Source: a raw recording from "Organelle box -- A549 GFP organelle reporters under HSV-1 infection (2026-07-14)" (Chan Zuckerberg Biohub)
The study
Live A549 human lung adenocarcinoma cells, each well carrying one GFP-tagged organelle marker, are left uninfected or given mCherry-tagged herpes simplex virus 1 (HSV-1) at MOI 3, and imaged every 3 h on a spinning-disk confocal.

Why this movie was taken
It is one of 32 infected fields (wells C2, D2) for this marker, with 18 uninfected fields (A2, B2) as controls; nobody chose it for what it shows. This is well D2, virus added. Four panels of one field: top left, GFP, archive-labelled EDC4 (P-bodies), but the name is doubtful: the pattern matches ATG101 (autophagosome formation sites) on other plates, so lines may have been swapped; top right, label-free phase; bottom left, viral mCherry, which reports infected cells; bottom right, Hoechst (DNA). GFP is a maximum projection that may not span the full cell depth; the others are single planes. Six frames: 0, 3, 6, 9, 12, 15 h after virus addition; 0.351 µm per pixel. Fluorescence has gamma 0.7 and fixed contrast; bright parts can saturate. Bleaching, drift and focus are uncorrected; cells may move, divide or detach between frames.

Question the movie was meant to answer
Do the GFP pattern, cell shape, nuclear DNA stain and viral mCherry signal change over 15 h after virus addition, and if so when and in which cells?

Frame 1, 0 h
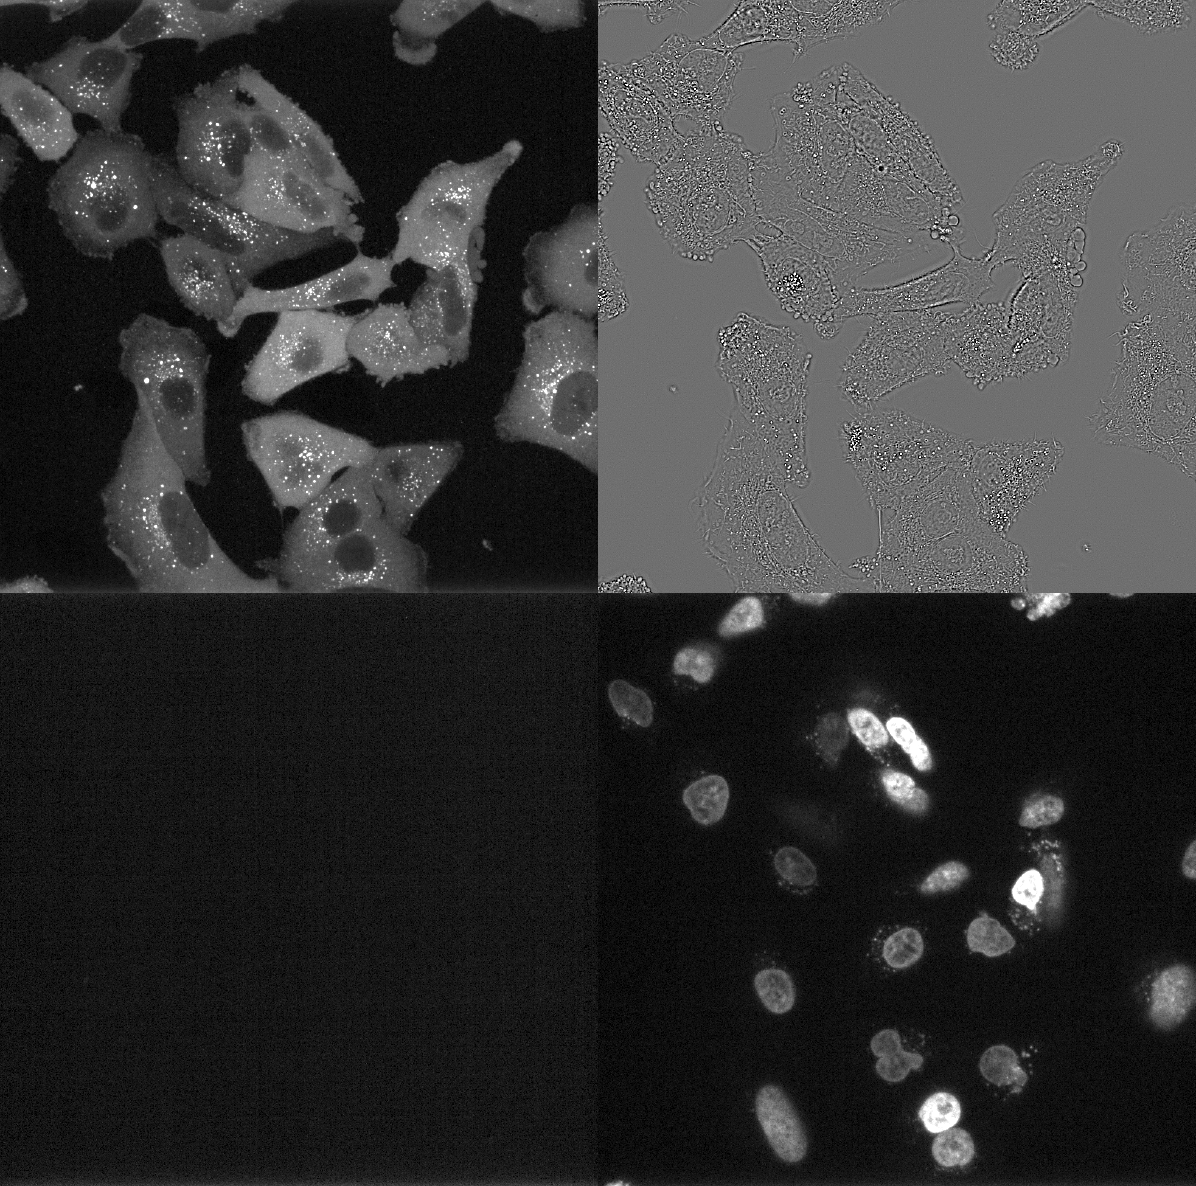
These A549 cells are spread, migratory lung epithelial cells, and the experiment asks how HSV-1 remodels them. From other work, capsids travel to the nuclear pores and release DNA into the nucleus. Viral genes then switch on in a cascade, genomes replicate in compartments that displace host chromatin, and host mRNA is degraded. The GFP marker would probe different processes depending on its identity. EDC4 scaffolds mRNA decapping in P-bodies, whereas ATG101 belongs to the ULK1 complex that starts autophagosomes, a pathway HSV-1 restrains partly through ICP34.5 binding Beclin 1. The pattern alone cannot settle which it is.

At 0 h the cells look uninfected. The GFP protein is diffuse in the cytosol, largely excluded from nuclei, and concentrated in many puncta, often near the nucleus; its level and puncta number differ between cells before any viral effect. The cells are flat and attached, with ruffled or tapered edges and granular cytoplasm. Most nuclei are oval with dark, probably nucleolar, gaps in Hoechst, although a few are lobed and DNA staining varies widely. Hoechst specks around several nuclei could be mitochondrial DNA or dye held in vesicles. No cell shows viral mCherry above background, as expected before viral gene expression; incoming particles may simply be too dim to detect.

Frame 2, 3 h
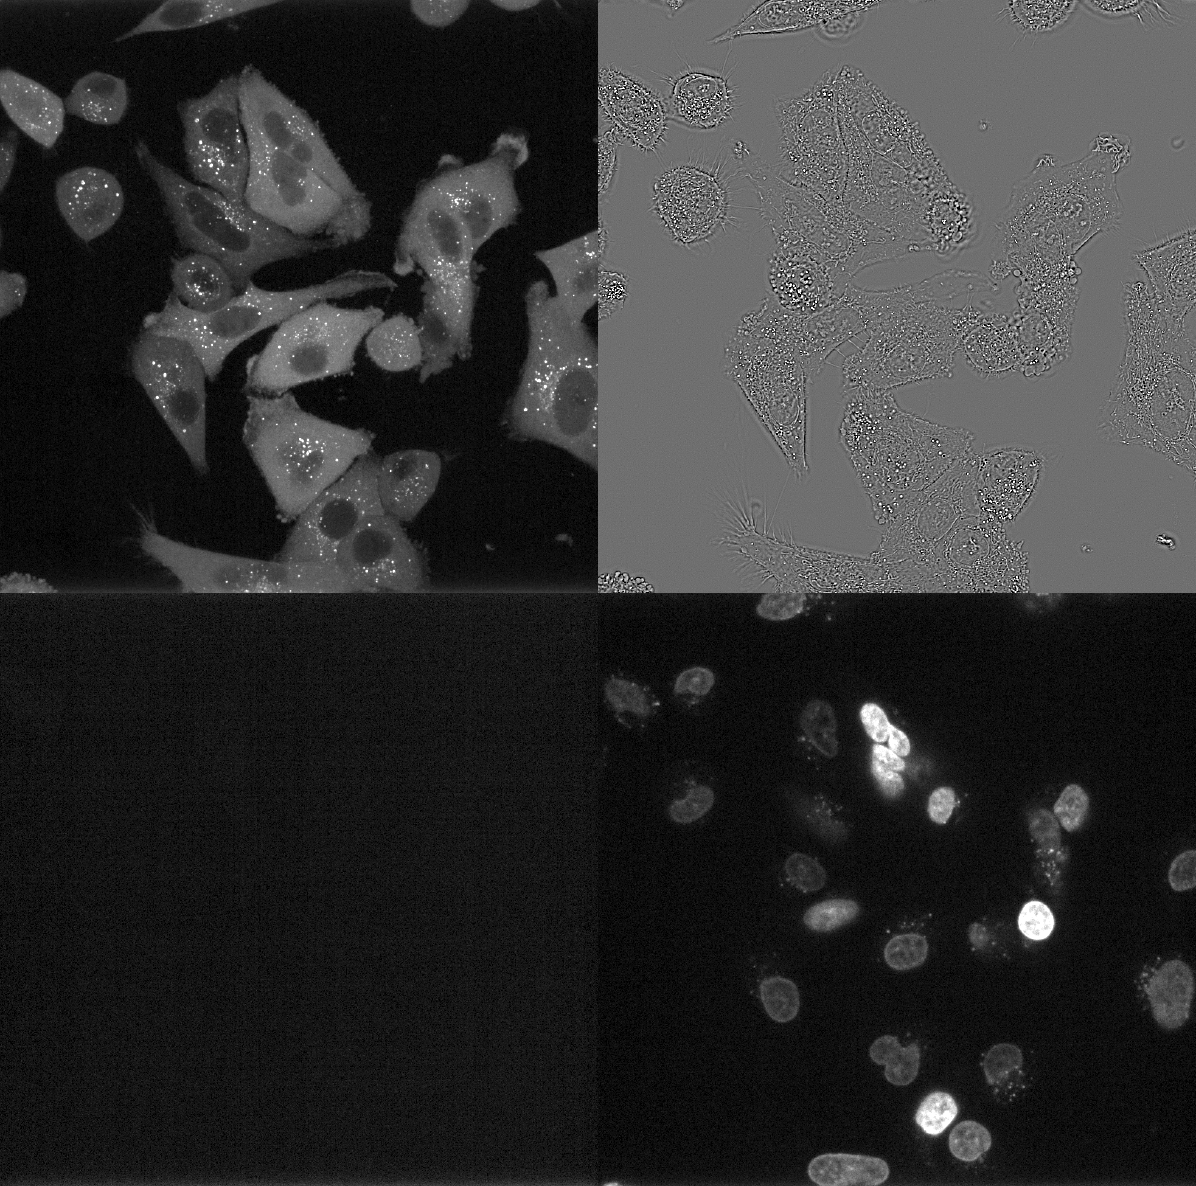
Cells are loosening their grip on the substrate before any viral protein is detectable. Several that were flat at 0 h, notably two near the left edge and a few within or beside the central groups, have contracted into compact, rounder bodies, and the share of the field covered by cells has dropped from about 45% to 35%. Fine radial threads around some, and trailing from the large cell that has shifted toward the bottom edge, are probably retraction fibres. Nuclei of the rounded cells keep an interphase look, so mitosis is an unlikely explanation. Uninfected fields hold or gain coverage over the same 3 h, which ties the contraction to virus exposure rather than ordinary motility, although differences between wells cannot be excluded. Other work places HSV-1 rounding mainly around late gene expression, with actin fibres changing somewhat earlier (PMC7948757), so entry or early viral proteins may be acting here. Many neighbours stay spread.

No cell shows mCherry, which fits a late-expressed or slowly maturing reporter and does not rule out early infection. GFP puncta persist, and Hoechst shows no clear chromatin margination. In the upper group, a sharp cleft separates a dimmer-GFP cell with one nucleus from a cytoplasm nearly twice as bright that holds several crowded nuclei, so these are still separate cells; whether the bright part is one multinucleate cell or overlapping cells is unclear.

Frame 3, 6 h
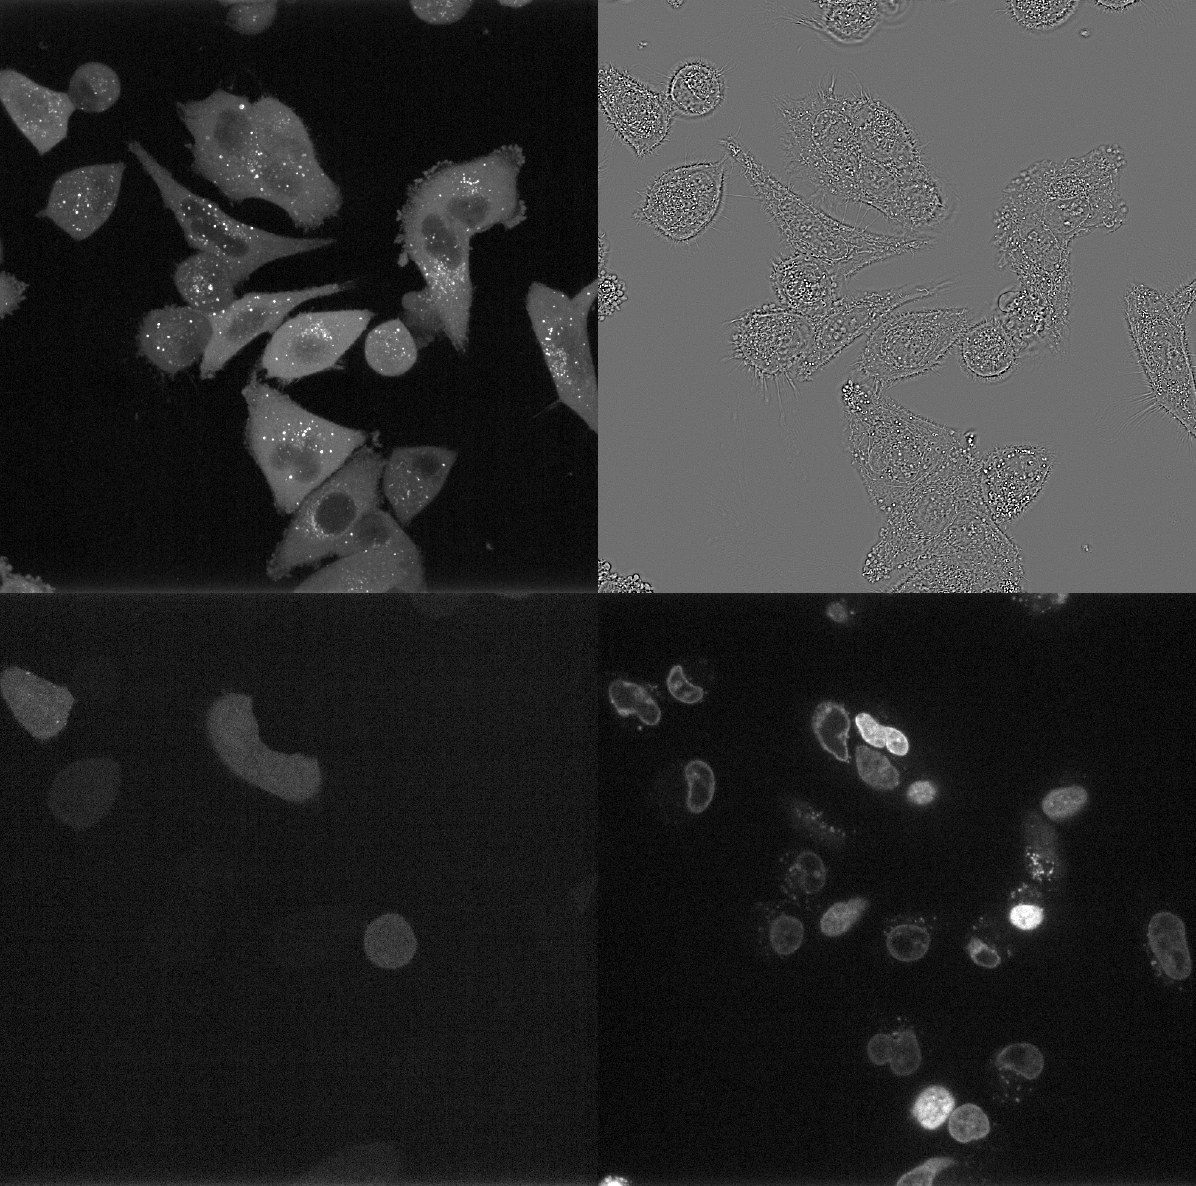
Viral gene expression has become detectable in a subset of cells, with mCherry appearing between 3 and 6 h. Signal is clearest in the flat cell at the upper left, a crescent-shaped cell in the upper group and the central round cell; a few others are faint. It fills these cells almost evenly, suggesting a largely soluble reporter, with a few small foci in the upper-left cell.

Several of these nuclei now show Hoechst concentrated in a rim around a darker interior. This fits viral replication compartments pushing chromatin to the envelope, though viral DNA is not labelled here.

The crescent-shaped cell is probably a product of fusion. The cleft and the nearly two-fold GFP step that divided the upper group at 3 h are almost gone, and mCherry fills one body containing the dim cell's nucleus and a second nucleus from the formerly brighter side. HSV-1 glycoproteins on an infected cell's surface can fuse it to a neighbour (PMC13556964), but overlap complicates the reading. By contrast, mCherry stops sharply beside the two very bright nuclei, so these belong to a separate cell nestled against the crescent.

Contraction continues, and cells now cover only about 27% of the field. Rounding and reporter are loosely linked in time: the central round cell was already compact at 3 h, a faintly positive left cell has become angular again, a spindle cell has rounded up without detectable reporter, and the strongly positive upper-left cell is flat. Rounding can therefore precede the reporter, reverse, or not occur. GFP puncta look sparser in the crescent-shaped cell, but their density across the field has barely changed.

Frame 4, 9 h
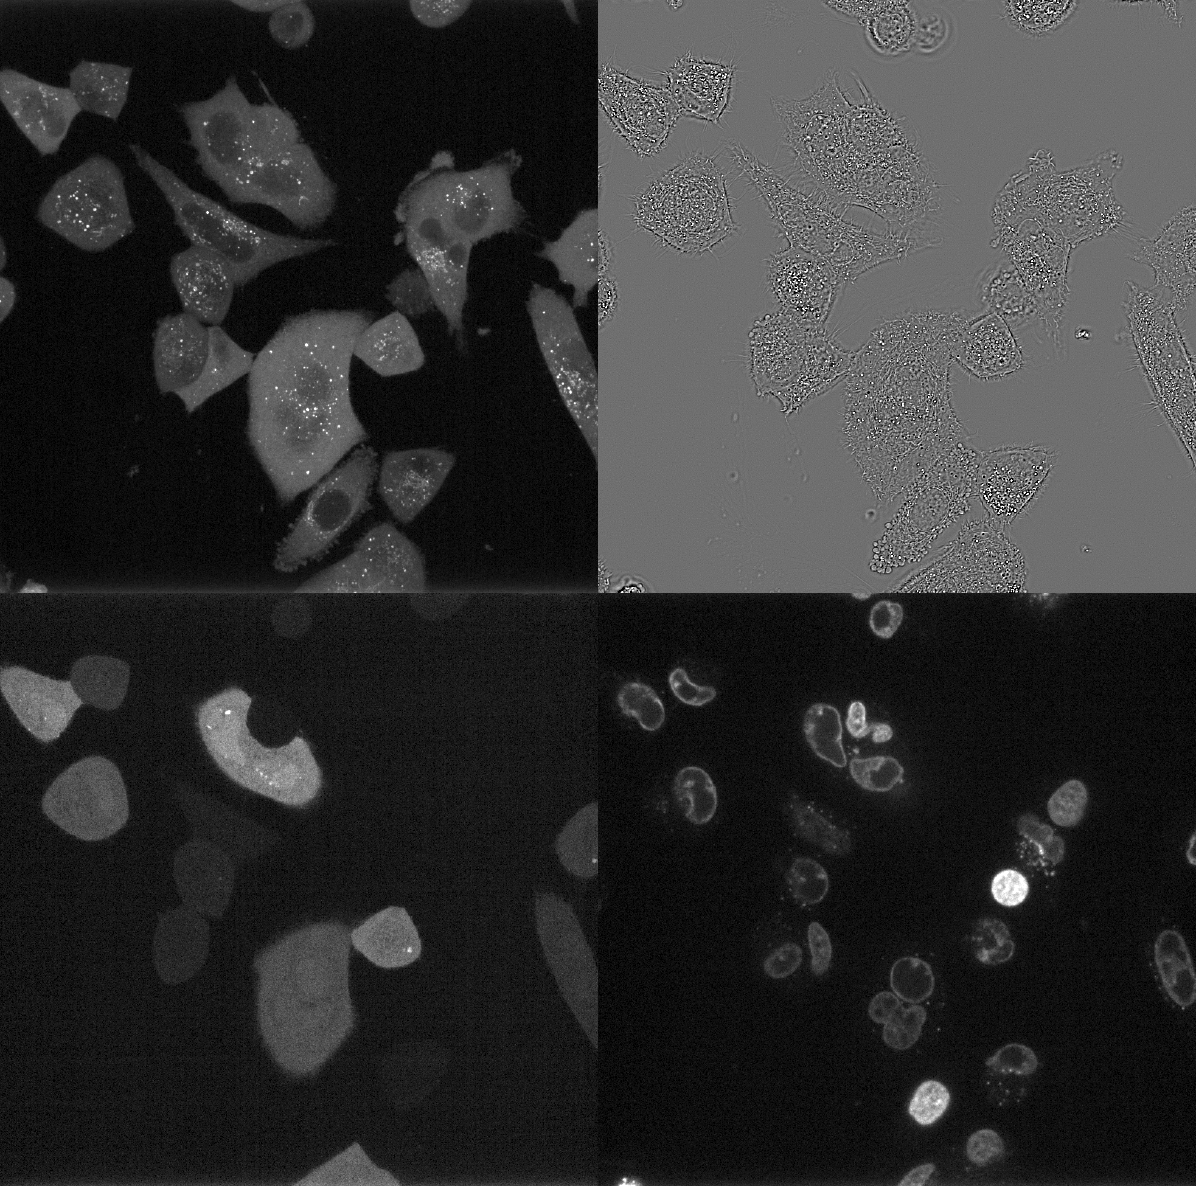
Viral gene expression has risen and spread to more cells. mCherry has brightened in the cells positive at 6 h and is now clear in the large central cell, two cells at the right edge and one at the bottom; several others are faint. This staggered onset probably reflects different entry times or viral doses. Small mCherry foci in the crescent-shaped cell could be viral assemblies or reporter in lysosomes. The nuclei of that cell and of the large cell are already slightly brighter in mCherry than their cytoplasm, by roughly 15-20%, so some reporter is probably entering nuclei.

The crescent-shaped cell's second nucleus has gone from evenly filled to rimmed, and the large cell's upper nucleus also shows a thin DNA rim, as expected if replication compartments expand. Negative cells in the right group keep filled nuclei.

Two neighbouring central cells at 6 h, whose diffuse GFP differed by about a quarter, now appear as one body with even GFP, even cytoplasmic mCherry and nuclei from both. This suggests virus-driven fusion, though overlap remains possible; multinucleate A549 cells also exist without virus, so the merging is the evidence, not the number of nuclei.

Two positive cells that were round have re-spread, so infection does not impose steady rounding. GFP puncta remain plentiful in strongly positive cells, including the crescent-shaped one, which argues against their loss on infection.

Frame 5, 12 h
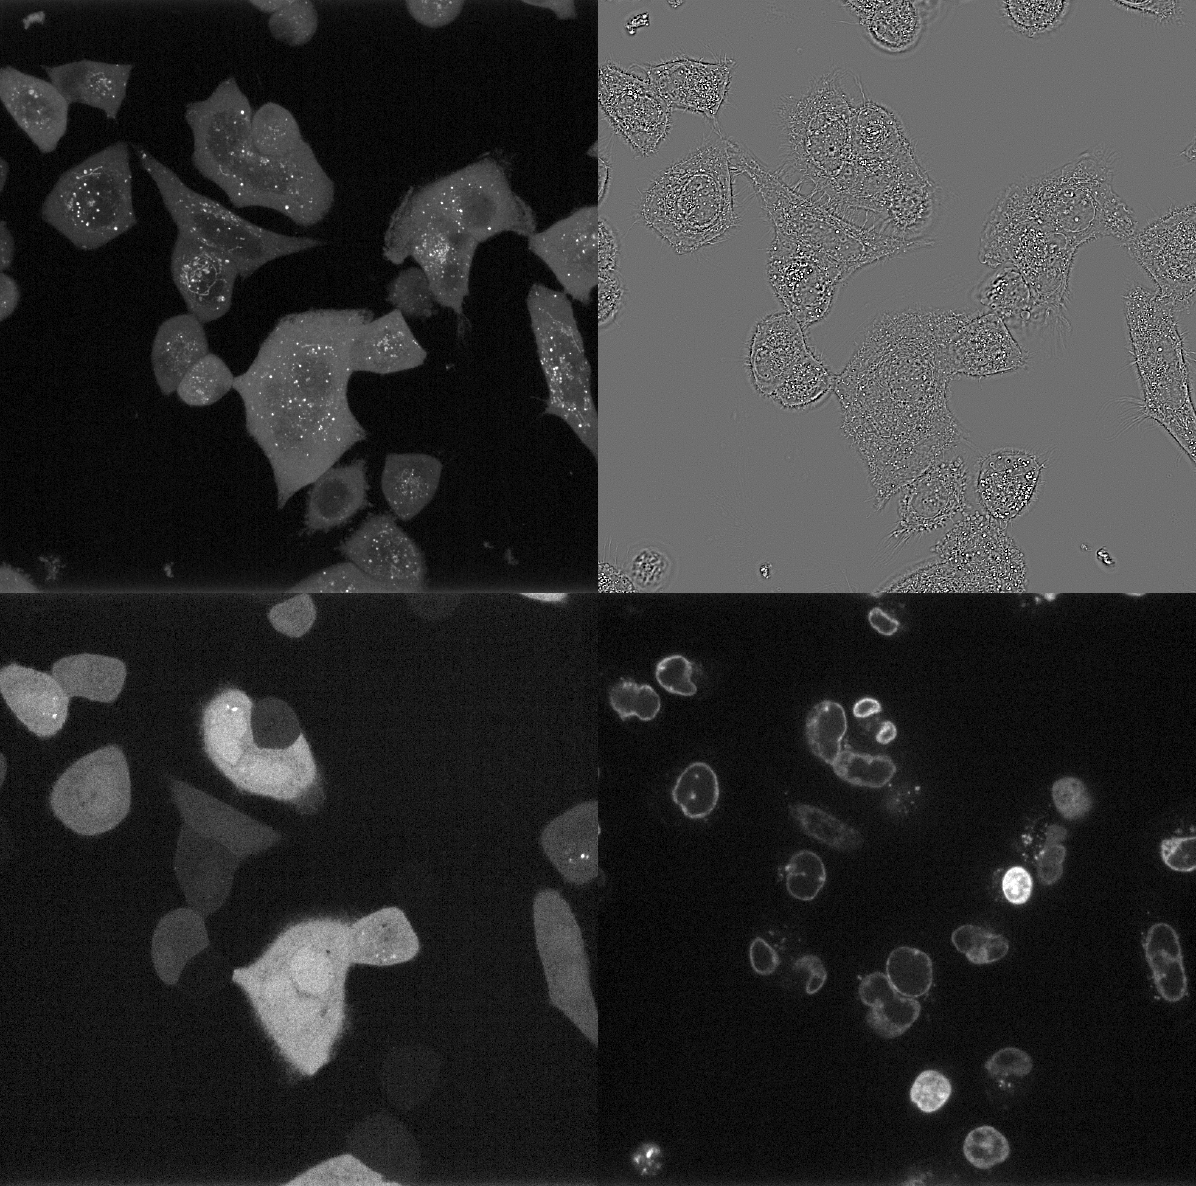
Infection is now advancing through a mostly positive population. mCherry has risen about threefold since 9 h in the large multinucleate cell, which overtakes its smaller neighbour; many templates active in shared cytoplasm could explain this, though it is a guess. The reporter excess over nuclei has grown in that cell and in the crescent-shaped one, most plainly over the large cell's upper nucleus at about 1.3-1.4 times the cytoplasm. Nuclear accumulation of a tagged viral protein or simply a thicker cell there could produce this.

The cell nestled in the crescent has turned faintly positive, and its two small nuclei have become rimmed. Its mCherry is far below the crescent's across a sharp border, so this is a separate, later infection. The round-nucleus cell at the left shows a smooth DNA rim with only small internal dots in this plane; larger replication compartments would look like this, but nuclear rotation or focus could also hide an internal clump. The negative right-hand group and lower small cell keep filled nuclei.

GFP puncta persist. In the weakly positive cell below the spindle cell, some have become curved strands around the nucleus, and thinner strands or short rods also appear in the right-edge elongated cell and the left round-nucleus cell. Elongated membranes would suit an autophagy protein better than P-bodies, but this does not identify the marker.

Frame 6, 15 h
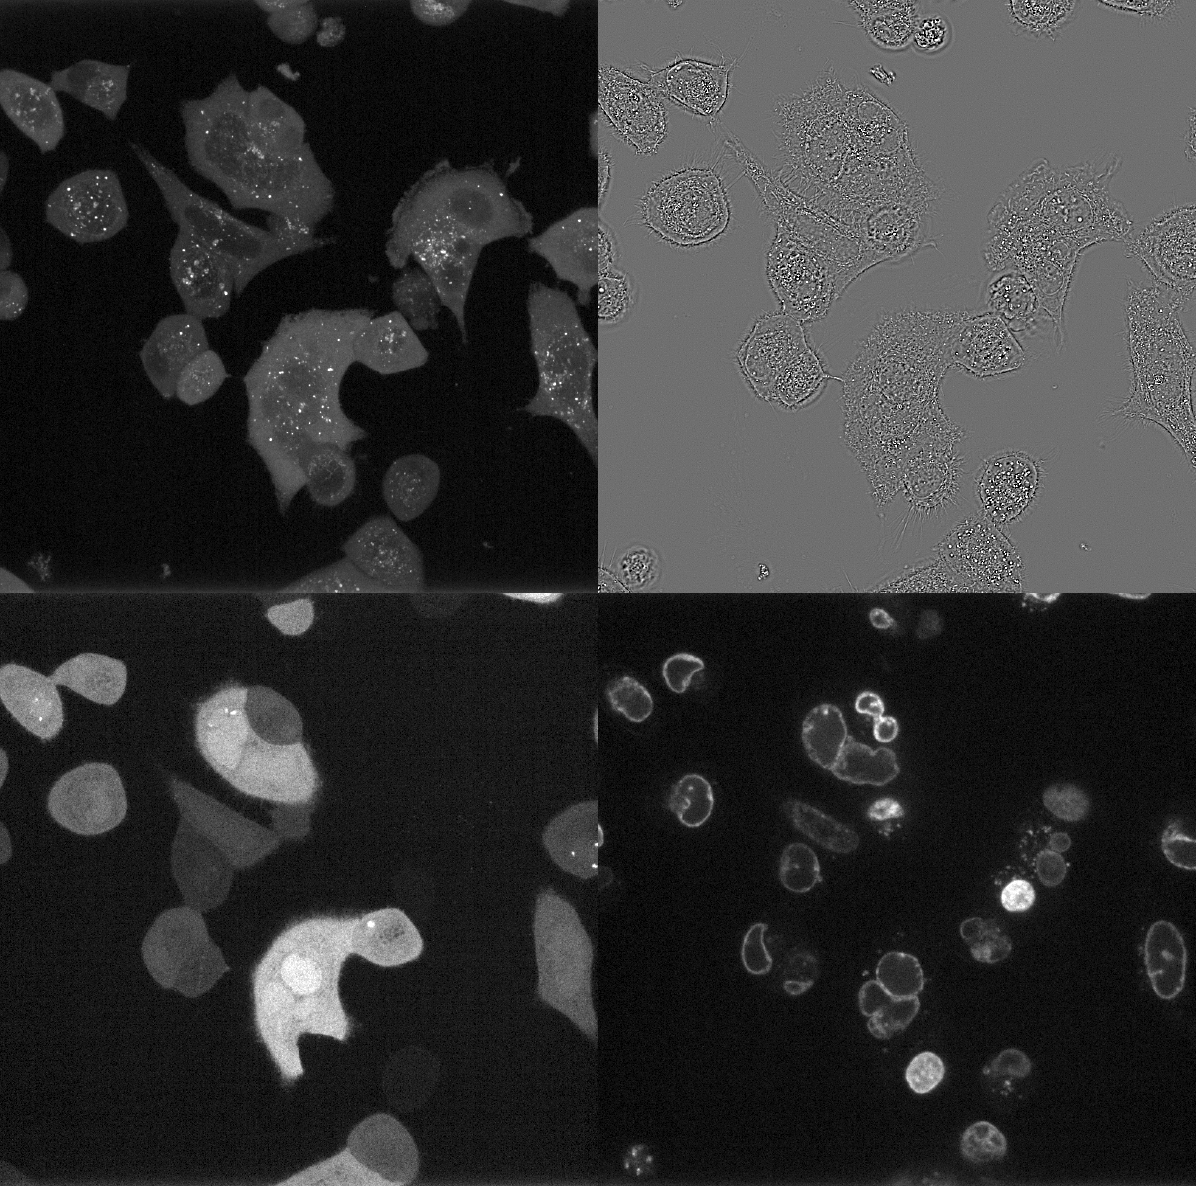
Infected cells keep accumulating viral product, and onset continues in stragglers. In the large multinucleate cell, mCherry is now concentrated over the upper, rimmed nucleus with a sharp edge, favouring nuclear accumulation over mere thickness; its lobed nucleus is less enriched, at about 1.15 times the cytoplasm against roughly 1.35 times. The left process has retracted.

The smaller partner of the left pair has gone from almost negative to about 70% of its neighbour's mCherry level. Their GFP levels still differ across a boundary, which favours separate late expression over fusion. The bottom cell has also clearly turned positive, and the compact dim cell beside the right-hand group shows a trace of reporter. By contrast, the filled-nucleus lower small cell, now rounded and pressed into the large cell's edge, stays mCherry-negative, so contact has not produced detectable expression or mixing.

The right-edge elongated nucleus has a smooth rim but keeps bars of DNA inside, and the left round-nucleus cell shows an internal DNA fold, so host chromatin is not fully cleared from these interiors.

GFP puncta persist. The curved strands have broken up into clumps in the weakly positive cell, yet a fine GFP mesh now overlies the nucleus of the mCherry-negative lower small cell, so strand formation does not require detectable viral expression. Most cells remain attached, without widespread lysis.

